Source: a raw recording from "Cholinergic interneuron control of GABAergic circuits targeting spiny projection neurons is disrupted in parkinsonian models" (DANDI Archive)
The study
The authors ask how striatal cholinergic interneurons control GABAergic circuits targeting spiny projection neurons, comparing healthy mice with Parkinson's disease models, using brain slices and simulations.

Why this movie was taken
It is one of many repeated trials imaging electrically evoked acetylcholine release in control and model mice (here model mouse 1, slice 3, field 1, trial 1; male C57BL/6, keyword dopamine depletion). Not chosen for what it shows. A live 280 µm sagittal striatal slice is imaged by two-photon microscopy; GRAB-ACh3.0 is a membrane sensor that brightens on binding extracellular acetylcholine. Left: fluorescence, fixed contrast. Right: dF/F against the 3 s before the pulse, black -20% to white +150%, more heavily smoothed, dim pixels damped. The field is a disc 50 µm across; the black corners and central dot are unscanned. Fine flicker is photon noise. Pixels 0.13 µm, enlarged 3x. The clip runs 0 to 12.28 s (240 frames, about 0.05 s apart); one electrical pulse is logged at 4.95 s, from a bipolar electrode outside the field. Frames are smoothed over 3 in time, blurring onset slightly; motion and bleaching are uncorrected. Any drug condition is not stated in the caption. No structures are labelled.

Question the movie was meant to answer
Does the acetylcholine signal change around the single pulse, and if so when, where, how much and for how long?

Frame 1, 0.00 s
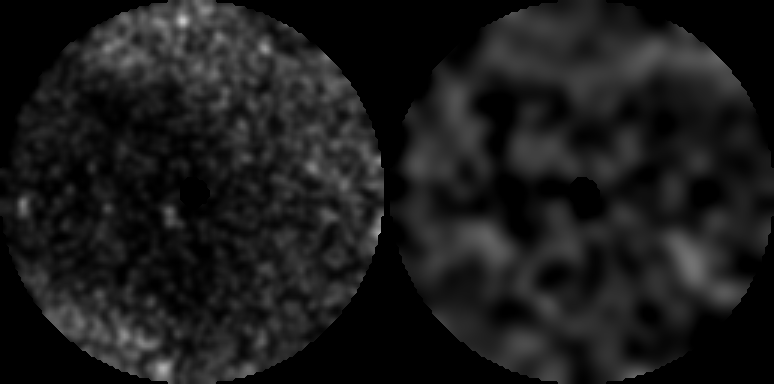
Before the pulse, the striatal neuropil is at rest, with no sign of an organised acetylcholine release event. Known from other work, cholinergic interneurons are only about 1% of striatal neurons, but they are autonomous pacemakers whose axons carry release sites every few micrometres (PMC9142149). Calcium entry at their varicosities releases acetylcholine, which acts on nicotinic receptors, including those on GABAergic interneurons that inhibit spiny projection neurons, and on muscarinic receptors. Modelling suggests that diffusion dilutes each release within milliseconds (PMC8878708), while acetylcholinesterase sets how long a shared signal lasts in slices (PMC13449880); muscarinic autoreceptors and dopamine D2 receptors restrain release. Dopamine loss, the likely condition of this model mouse, removes part of that restraint, though how it alters release here is what the trial tests.

GRAB-ACh3.0 in cell membranes reports extracellular acetylcholine, more slowly than the transmitter comes and goes. Its resting fluorescence is uneven, strong along most of the field's margin and weak in a broad zone running from the centre to one edge, probably reflecting sensor-bearing neuropil around a fibre bundle or somata that carry little sensor. dF/F stays low, and its faint patches are consistent with photon noise, so they cannot be read as release sites. A tonic acetylcholine level could be present but hidden, since dF/F shows only departures from baseline.

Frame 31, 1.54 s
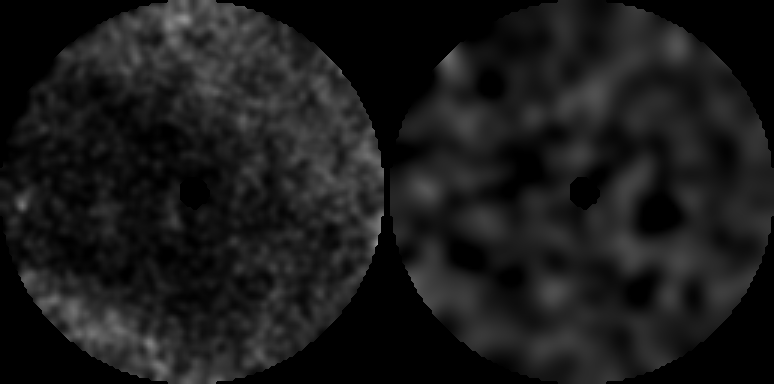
The striatal neuropil stays at rest, with no acetylcholine transient that stands out from the noise over these 1.5 s. Patches of higher dF/F appear in different places from one sampled moment to the next and do not grow or spread, so they give no evidence of local release. The cholinergic axons may still be releasing at a low, tonic rate: in other slice work these interneurons fire spontaneously, but unsynchronised varicosities, with fast dilution and hydrolysis of what each one releases, would probably leave only a flat average here. That average is indeed nearly flat, slipping by only about 1%.

The resting GRAB-ACh3.0 pattern persists, with a weak central zone and stronger margins, so it reflects stable sensor distribution or uneven illumination rather than passing acetylcholine. A small bright spot near the centre looks fainter by the end, but it is too close to the noise to count as a change in transmitter.

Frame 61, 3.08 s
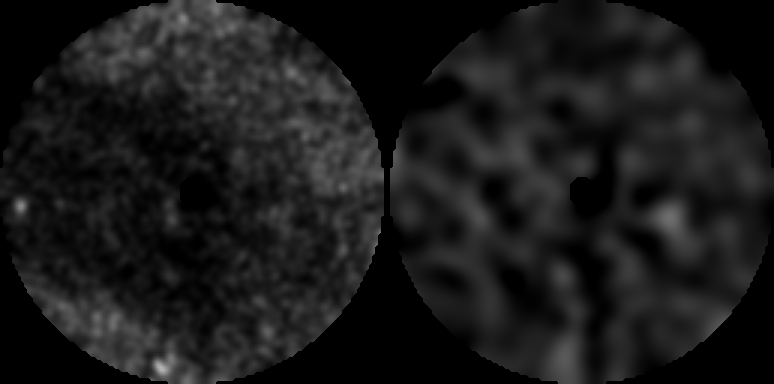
The striatal neuropil remains at rest, and its cholinergic axons produce no release event that rises above the noise. The dF/F patches, including a small brighter one in the current frame, change place and shape within about a quarter of a second and do not spread or decay in place as a local acetylcholine transient probably would. Averaged over the field, GRAB-ACh3.0 is about 3% dimmer than in the first 1.5 s; every other trial checked, control or model, starts similarly high, so bleaching is a better guess than falling acetylcholine. From about 1.95 s these frames also belong to the baseline, so a steady tonic level is subtracted by definition.

A few small puncta, at the margins and near the centre, keep their positions through the flicker without a matching, lasting dF/F rise. They are probably sensor-rich membrane or autofluorescent material rather than active varicosities. The central punctum noted earlier as fainter is visible again, which supports reading that dip as noise.

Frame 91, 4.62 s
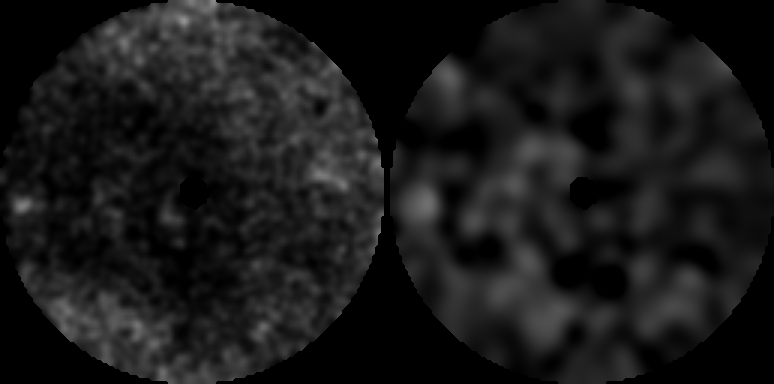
The neuropil is still at rest a third of a second before the pulse, and its cholinergic axons have produced no coordinated acetylcholine release in this interval. GRAB-ACh3.0 shows no field-wide rise or fall, so there is also no sign of large bleaching, drift or a slow change in tonic acetylcholine that could be mistaken for an evoked response.

A brighter dF/F patch now lies beside the sensor-bright punctum at the margin, but that area was dark a quarter of a second earlier. A single varicosity releasing spontaneously could do this, but noise or slight tissue movement is more likely. Another patch appears near one edge in several samples, shifting in position and fading in between. This softens the earlier statement that patches never recur, without making it a release site. Against this patchy background, evoked release should be recognisable as a rise shared by many regions and locked to the pulse.

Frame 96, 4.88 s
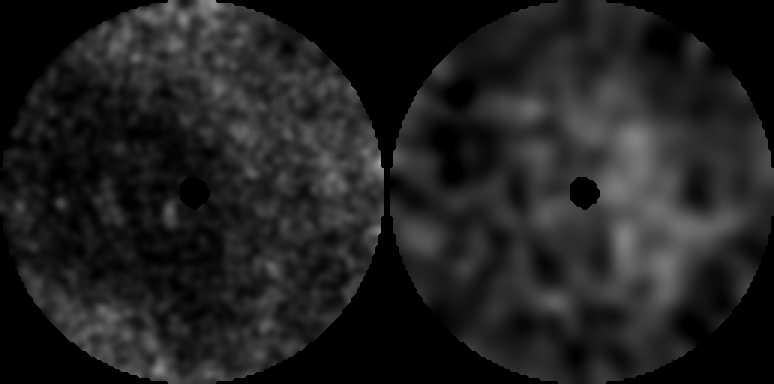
Cholinergic axons probably begin releasing acetylcholine together here, in response to the pulse. GRAB-ACh3.0 stays at its patchy baseline through 4.83 s, then in one frame its dF/F rises across a broad, connected area from the centre toward one side, reaching very roughly 30 to 50% at its brightest. That is wider than any earlier flicker, though one frame cannot settle it. The label precedes the logged 4.95 s, but three-frame smoothing can pull in the start of the response, so this is not evidence of release before the pulse.

The shock probably depolarises many axons at once, opening calcium channels at their varicosities. Acetylcholine would then briefly outrun acetylcholinesterase and bind the sensor over many micrometres. Most of the margin still looks near baseline. This could reflect uneven release, but if parts of the field were scanned before the pulse, they would also lag, so the pattern does not yet map active axons or a direction of spread.

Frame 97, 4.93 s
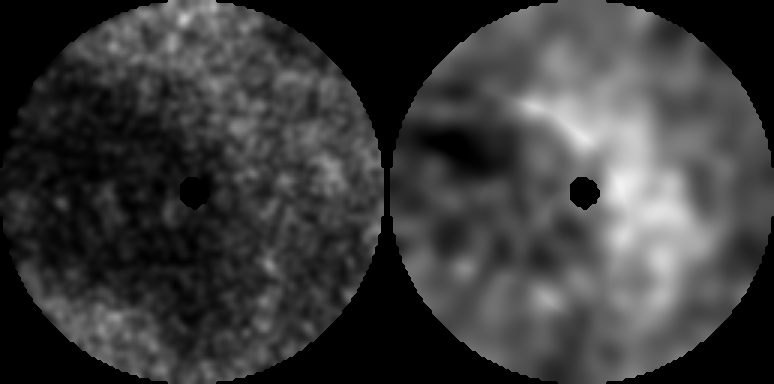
The cholinergic axons have now released acetylcholine together, confirming the tentative onset in the last note. Within one frame, GRAB-ACh3.0 brightens further in the same connected region, from beside the centre across one side, where dF/F climbs to roughly 100 to 140%. The margins, near baseline before, now sit at very roughly 30 to 50%. A rise this large, shared and pulse-timed is far beyond the earlier flicker and fits many varicosities firing at once, faster than diffusion and hydrolysis can clear their output.

The response is uneven: the strongest band borders the sensor-poor zone, whose core has risen only about 20 to 25%, with one patch still dark. That zone may hold a fibre bundle or somata with few release sites or little sensor membrane. The lead of the inner tissue over the margins is probably scan order rather than biology: it runs outward from the centre on all sides and appears in other trials, including controls. Smoothing still blurs the onset, so this is not a travelling wave of transmitter.

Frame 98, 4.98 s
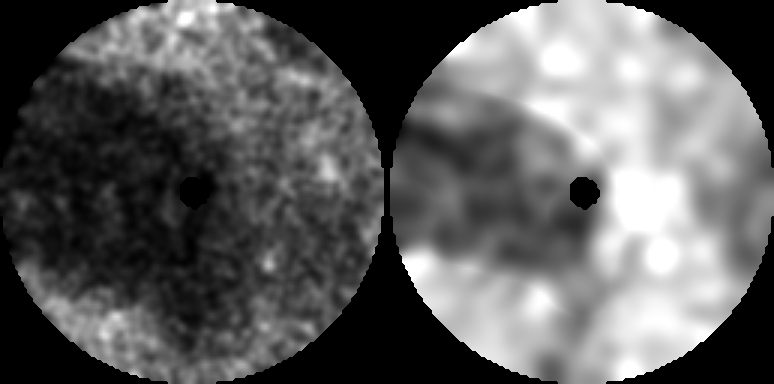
Acetylcholine now acts on sensor-bearing membrane across nearly all the surrounding neuropil, so the shock has recruited cholinergic varicosities throughout the field rather than one cluster. In one frame, GRAB-ACh3.0 dF/F at most margins climbs from about 30 to 50% to roughly 80 to 140%. Beside the centre small areas reach the 150% display ceiling, but the fluorescence itself is not clipped and has risen about 150% there on average. The margins catching up this fast favours scan lag over weak release, though one edge still trails. Part of the rise comes from frame smoothing and the sensor's own binding time, reported as about 0.1 s (PMC9363114), so continued brightening need not mean continued release.

The sensor-poor zone responds too, but weakly: its core is up roughly 35 to 40%, about a third of its neighbours, so acetylcholine probably reaches what little membrane it shows, although light from above and below could contribute. Its border is fairly sharp, it is some 20 to 25 µm across, and it continues to the edge of the field. That makes a fibre bundle likelier than a single soma.

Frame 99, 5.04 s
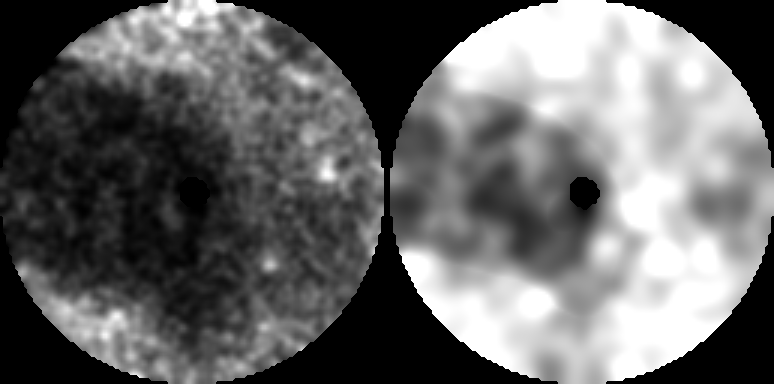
Acetylcholine binding to the sensor now peaks, with GRAB-ACh3.0 fluorescence about 120% above baseline averaged over the whole field. The margins on either side of the sensor-poor zone rise to roughly 140 to 150% on average, with patches at the display ceiling, which covers just under a fifth of the field. These margins repeat the climb seen beside the centre about one frame later, while the tissue beside the centre already eases from about 150 to 140%. That paired lag fits scan order plus three-frame smoothing better than acetylcholine spreading outward.

Diffusion and acetylcholinesterase have probably already removed much of the free transmitter, with the sensor's slower unbinding prolonging the signal. One patch near the far edge stays at only about 40 to 55%; its resting fluorescence is no weaker than the field average, so less release or unresponsive fluorescence is likelier than sparse sensor. The sensor-poor zone keeps its border and peaks at about 40 to 55% while its internal patches rearrange, so those patches look like noise rather than separate release sites.

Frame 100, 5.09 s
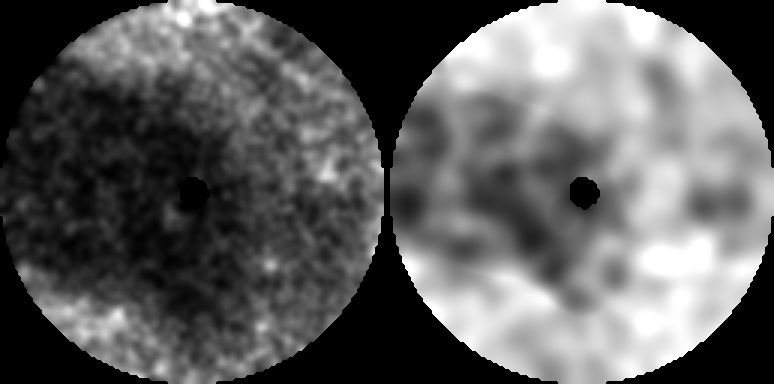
Acetylcholine signalling has passed its peak in most of the neuropil, just over 0.1 s after the shock. Sensor unbinding now seems to outpace new binding, as expected if the varicosities fired one brief, shared burst and the free transmitter was then diluted and hydrolysed. Averaged over the field, GRAB-ACh3.0 falls from about 120 to 105% above baseline, and the raw fluorescence of the sensor-bright margins drops with it, from roughly 140 to 150% to about 120 to 130%.

The fall is uneven. Tissue beside the centre, which rose first, leads it, as scan order predicts. A compact spot past the centre, about 2 µm across, stays near 240% above its own baseline, about twice its surroundings, as it has for three frames; that is too large for the flicker and could mark sensor-rich membrane or a stronger release site. The patch near the far edge is still the weakest outside the sensor-poor zone, and its persistence makes a real local difference in release or in responsive sensor more likely than flicker.

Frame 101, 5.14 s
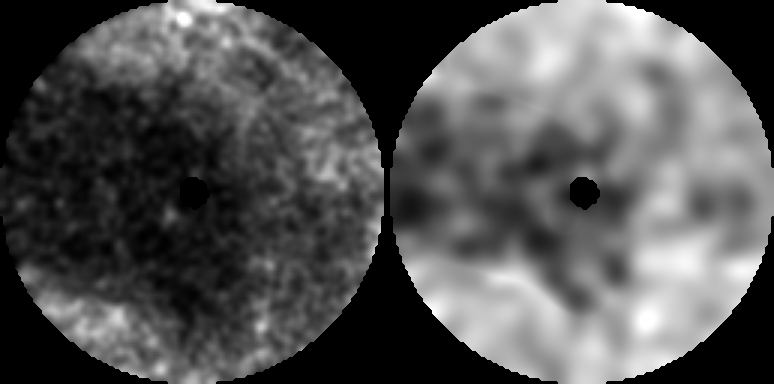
The acetylcholine signal is now declining across nearly all the neuropil, about 0.2 s after the shock, with no sign of a second wave of release. GRAB-ACh3.0 averages about 90% above baseline over the field. The opposite margin, patchily near the 150% ceiling a frame ago, has fallen to roughly 100 to 110%, matching the margin across the zone, while tissue beside the centre is already near 80%. The inner tissue leads the fall as it led the rise, so scan order explains much of this difference better than locally slower clearance.

Diffusion and acetylcholinesterase have probably removed most of the free transmitter, leaving a decay shaped by both lingering acetylcholine and sensor unbinding; in other slice work, blocking acetylcholinesterase lengthens this sensor's signal without raising a single-pulse peak (PMC13449880). The compact spot past the centre falls too, but at about 160% above its baseline it still stands well above its surroundings. The weak patch near the far edge keeps its place, supporting a real local difference, while patches inside the sensor-poor zone continue to rearrange like noise.

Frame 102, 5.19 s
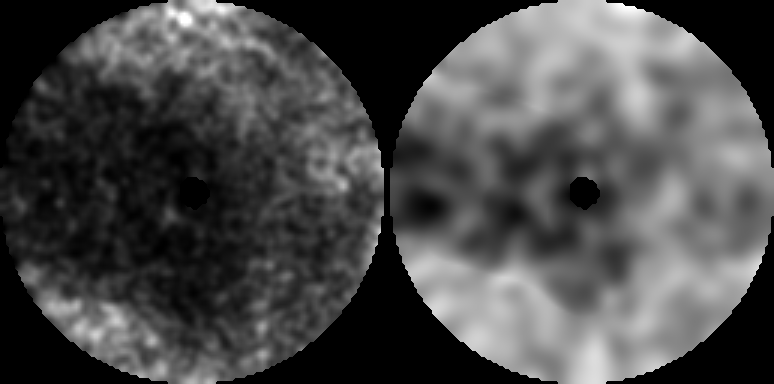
Sensor-bound acetylcholine keeps falling about a quarter of a second after the shock, and the places that had stayed brightest now join the decline. GRAB-ACh3.0 averages about 75% above baseline over the field and roughly 60% beside and past the centre, where it peaked first. The compact spot there drops steeply, from about 160 to 95%, and is less conspicuous in the smoothed dF/F, yet it remains well above its surroundings. Its excess at the peak was far beyond the flicker, so it is probably a real local difference: sensor-rich membrane, or a site of stronger release. Most margins ease more gently to about 65 to 100%, still far above baseline; a few small edge patches remain higher, but could be flicker.

No renewed rise is shared across the field, which fits one synchronous burst followed by acetylcholine clearance and slower sensor unbinding. One dark patch in the sensor-poor zone persists, though the core of that zone still averages about 25 to 30% above baseline, so it is not acetylcholine-free.

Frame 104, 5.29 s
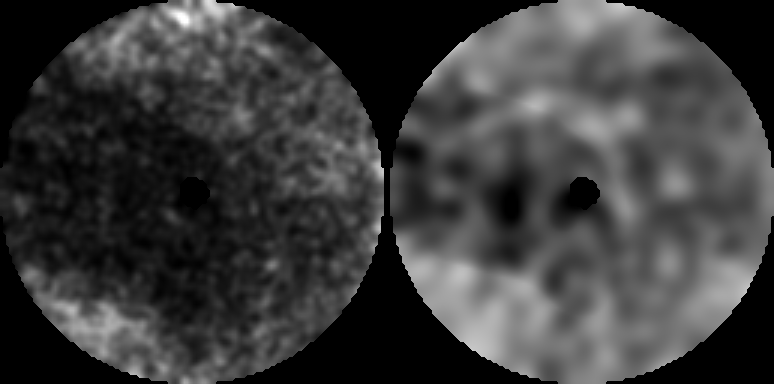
Sensor-bound acetylcholine keeps falling about a third of a second after the shock, but the neuropil no longer declines evenly. Past the centre GRAB-ACh3.0 is down to about 45% above baseline, whereas one sensor-bright margin across the sensor-poor zone still holds about 83%. This gap is larger than a one-frame scan lag explains, and an equally distant, equally sensor-bright margin has fallen to about 58%. The lagging margin did not peak higher, at about 140% against 150%, so locally slower clearance or more prolonged release is a better account than a larger initial burst, though this is one trial.

Averaged over the field, the signal has halved in about 0.3 s; beside the centre it took about 0.2 s, and the lagging margin has yet to halve. Clearance by diffusion and acetylcholinesterase plus sensor unbinding probably sets this pace. A curved band beside the centre stays at about 70 to 85%, assembled from shifting patches, so it is not evidence of renewed release.

The weak far-edge area now barely differs from its neighbours. The dark patch in the sensor-poor zone has faded while others appeared, so it was probably noise.

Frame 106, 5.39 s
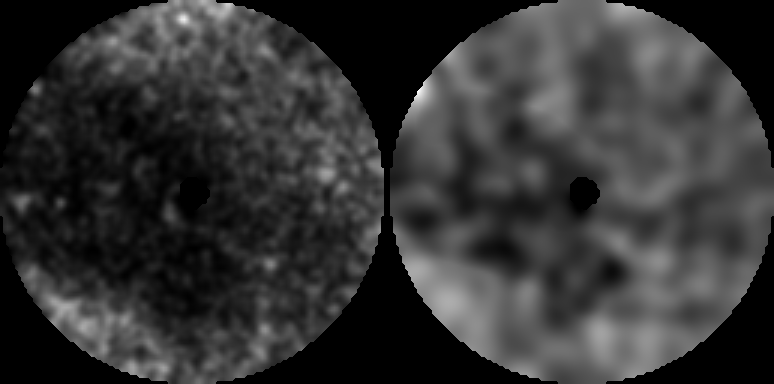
Sensor-bound acetylcholine is still unloading about 0.45 s after the shock, and the margin that lagged in the last note now joins the fall. GRAB-ACh3.0 there drops from about 83 to 56% above baseline, passing its half-peak near 0.4 s, about 0.1 s after the field as a whole, so the acetylcholine signal was delayed rather than sustained in that margin. It still stands above the rest of the sensor-bright neuropil, at about 40%, which keeps more prolonged release or slower clearance there possible. The compact spot past the centre also stays high, at more than double its resting fluorescence, while its surroundings are only some 40% up.

The curved band beside the centre breaks up and fades toward its surroundings, so it gives no support for a distinct release structure. A small bright spot at one edge stands out, but that dim place also flickered before the pulse and is probably noise. With no shared rebound, one burst followed by clearance and slower sensor unbinding remains the simplest account. Most neuropil is still above baseline, so recovery is incomplete.

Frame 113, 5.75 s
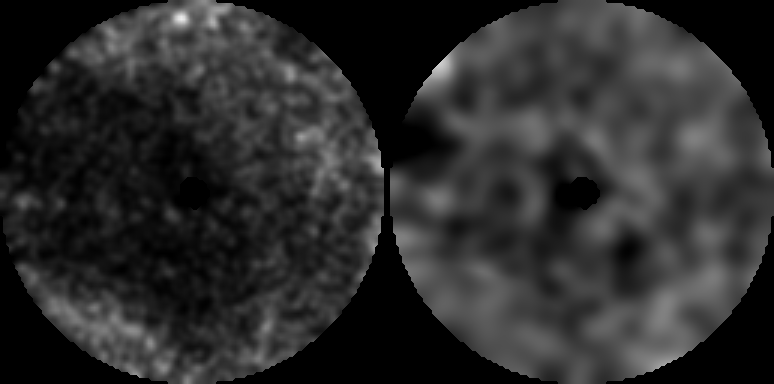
The acetylcholine signal stops falling smoothly and holds on a shoulder about 0.6 to 0.8 s after the shock. GRAB-ACh3.0 averaged over the field drops from about 39 to 31% above baseline by 5.55 s, then stays at 30 to 31% until 5.70 s and is still 28% at 5.75 s. Most parts of the field share the hold, including dim and bright tissue, so it is not local flicker. Five other trials of this preparation, control and model, show a weaker tail here, so slow sensor unbinding alone is an unlikely cause. Some acetylcholine probably persisted or was released late: the shock may also excite glutamatergic axons, and thalamic input can drive cholinergic interneurons to fire bursts in slices (PMC12187130). A brief focus shift remains possible, and one trial cannot separate these.

The margin that lagged is down to about 36%, against 30% elsewhere, so the regional gap has largely closed and any extra release or slower clearance there was temporary. Dark patches in the sensor-poor zone shift and fade, as noise would. The bright edge spot weakens and returns, but the same dim place flickered before the pulse.

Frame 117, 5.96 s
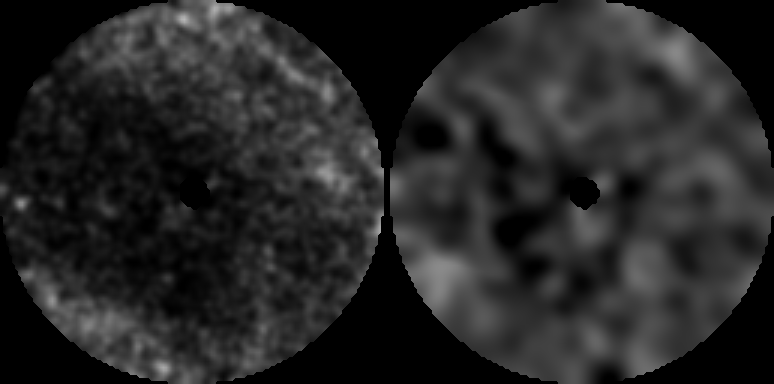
The acetylcholine signal resumes its fall about 1 s after the shock, ending the hold. GRAB-ACh3.0 averaged over the field drops from about 28 to 19% above baseline within 0.2 s, roughly twice as fast as during the preceding 0.2 s. Sensor unbinding alone should only slow with time, so this step suggests that acetylcholine had lingered, or a little had still been released, and then cleared; a small change in focus could imitate it. Most sensor-bearing neuropil now sits at about 10 to 35%, and the decline is visible mainly because so many regions share it.

The core of the sensor-poor zone has reached baseline on average, with dark patches that merge and break up within 0.1 s, so they are noise in dim tissue rather than acetylcholine dropping below rest. The edge spot that kept returning is gone at present, which weakens any case for prolonged release there. A patch at about 50 to 60% stands out in the sensor-bright margin for three frames, but overlapping smoothing makes it weak evidence for a new local release.

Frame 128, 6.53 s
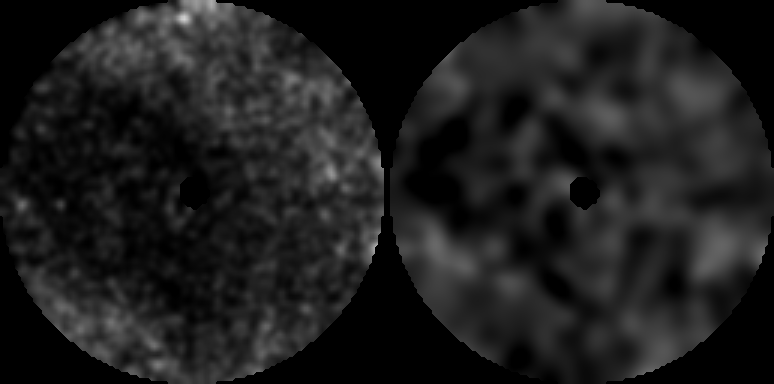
Acetylcholine signalling has all but ended about 1.6 s after the shock, and the neuropil is close to rest, though not fully there. GRAB-ACh3.0 averaged over the field slips from about 19 to 7% above baseline. It hesitates near 20% until about 6.1 s before falling again, a weaker echo of the earlier hold and close to the noise. This tail could combine lingering acetylcholine with the end of sensor unbinding, and slight bleaching could alter it.

The patch in the sensor-bright margin fades without spreading, so it was probably noise. The edge spot flashes back at about 6.1 s and vanishes again, as that dim place also did before the pulse, so it is not a release site. A band in the opposite margin stays brighter than its surroundings until about 6.3 s, then blends in, too weak to show prolonged release. In other work, cholinergic interneurons can pause after a burst, and a large loss of tonic acetylcholine might pull the signal below baseline. No shared undershoot appears, but the residual signal could hide one; dark patches in the sensor-poor zone keep rearranging like noise.

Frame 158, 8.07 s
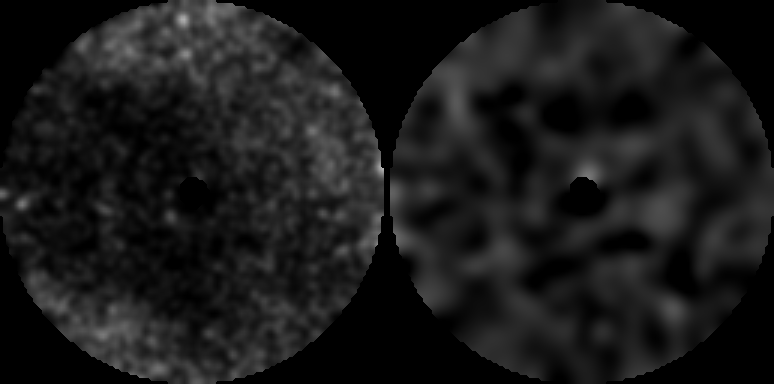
The striatal neuropil is back at its pre-pulse state about 3.1 s after the shock, so the evoked acetylcholine signal has ended as far as this trial can resolve. GRAB-ACh3.0 averaged over the field eases from about 7% above baseline to within about 1% of it, with most of that small change over by about 7.3 s and only shifting patches afterwards. Sensor unbinding is probably complete, and a residue of a percent or two would be lost in the noise and slow bleaching.

Beside the centre, a short, elongated patch brightens at 7.55 s to about 40 to 50%, matched in the raw fluorescence near the earlier punctum, but the same place is dark a quarter of a second later. A spontaneous local release is possible, but noise or a slight focus shift in a dim area is likelier. The field shows neither a shared rebound nor a shared undershoot, so a cholinergic pause finds no support here, although a small tonic drop could go undetected.

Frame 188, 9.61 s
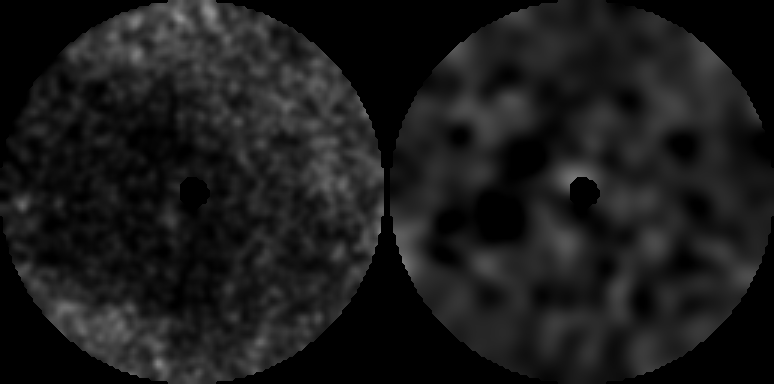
The striatal neuropil stays at rest from 3.1 to about 4.7 s after the shock, and its cholinergic axons produce no delayed or recurrent acetylcholine release that stands out from the noise. GRAB-ACh3.0 averages within about 1% of its pre-pulse level, with local flicker of roughly 10% either side, so the decay noted earlier had finished. The sensor-bright margins and the edge punctum also keep their places, with no measurable sideways shift of the tissue, which argues against drift creating this return to baseline.

A small patch bordering the unscanned centre brightens at several moments but is dark at 8.58 s. Spontaneous release from nearby varicosities is possible, but few, dim pixels there make noise likelier. The plateau suggests that one shock did not set off lasting, synchronised cholinergic activity, although unsynchronised tonic firing could have resumed, or never stopped, without showing here.

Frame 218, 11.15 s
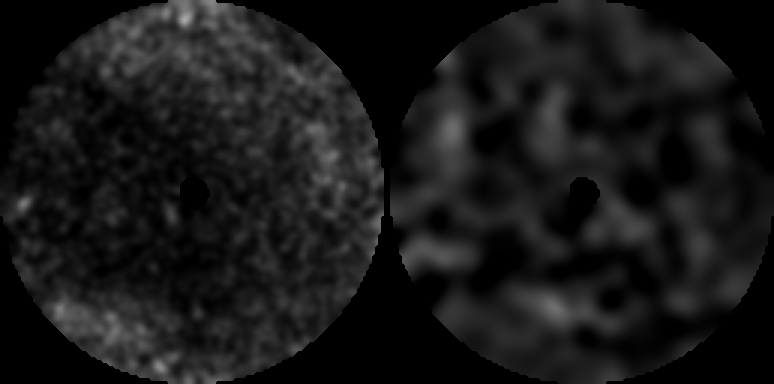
The striatal neuropil stays at rest out to about 6.2 s after the shock, and its cholinergic axons produce no late or repeated synchronous release. GRAB-ACh3.0 averages about 1 to 2% below its pre-pulse level, slightly lower than in the last interval. The sensor was already fading slowly before the pulse, and other trials, control and model, end similarly low, so bleaching explains this better than a loss of tonic acetylcholine. Brighter patches of about 30 to 45%, mostly in and around the sensor-poor zone, rearrange within a quarter of a second. The patch bordering the unscanned centre is gone by 9.87 s and only a weaker one appears nearby at 10.38 s, which favours noise over a release site.

The sensor-bright margins and small puncta persist in the raw fluorescence. The puncta inside the sensor-poor zone barely brightened during the response that more than doubled the neuropil signal, so they are probably autofluorescent material rather than sensor-rich membrane. The axons may be firing tonically again, but quick clearance and poor synchrony would probably keep that release hidden. This trial alone cannot show whether dopamine loss altered the response.

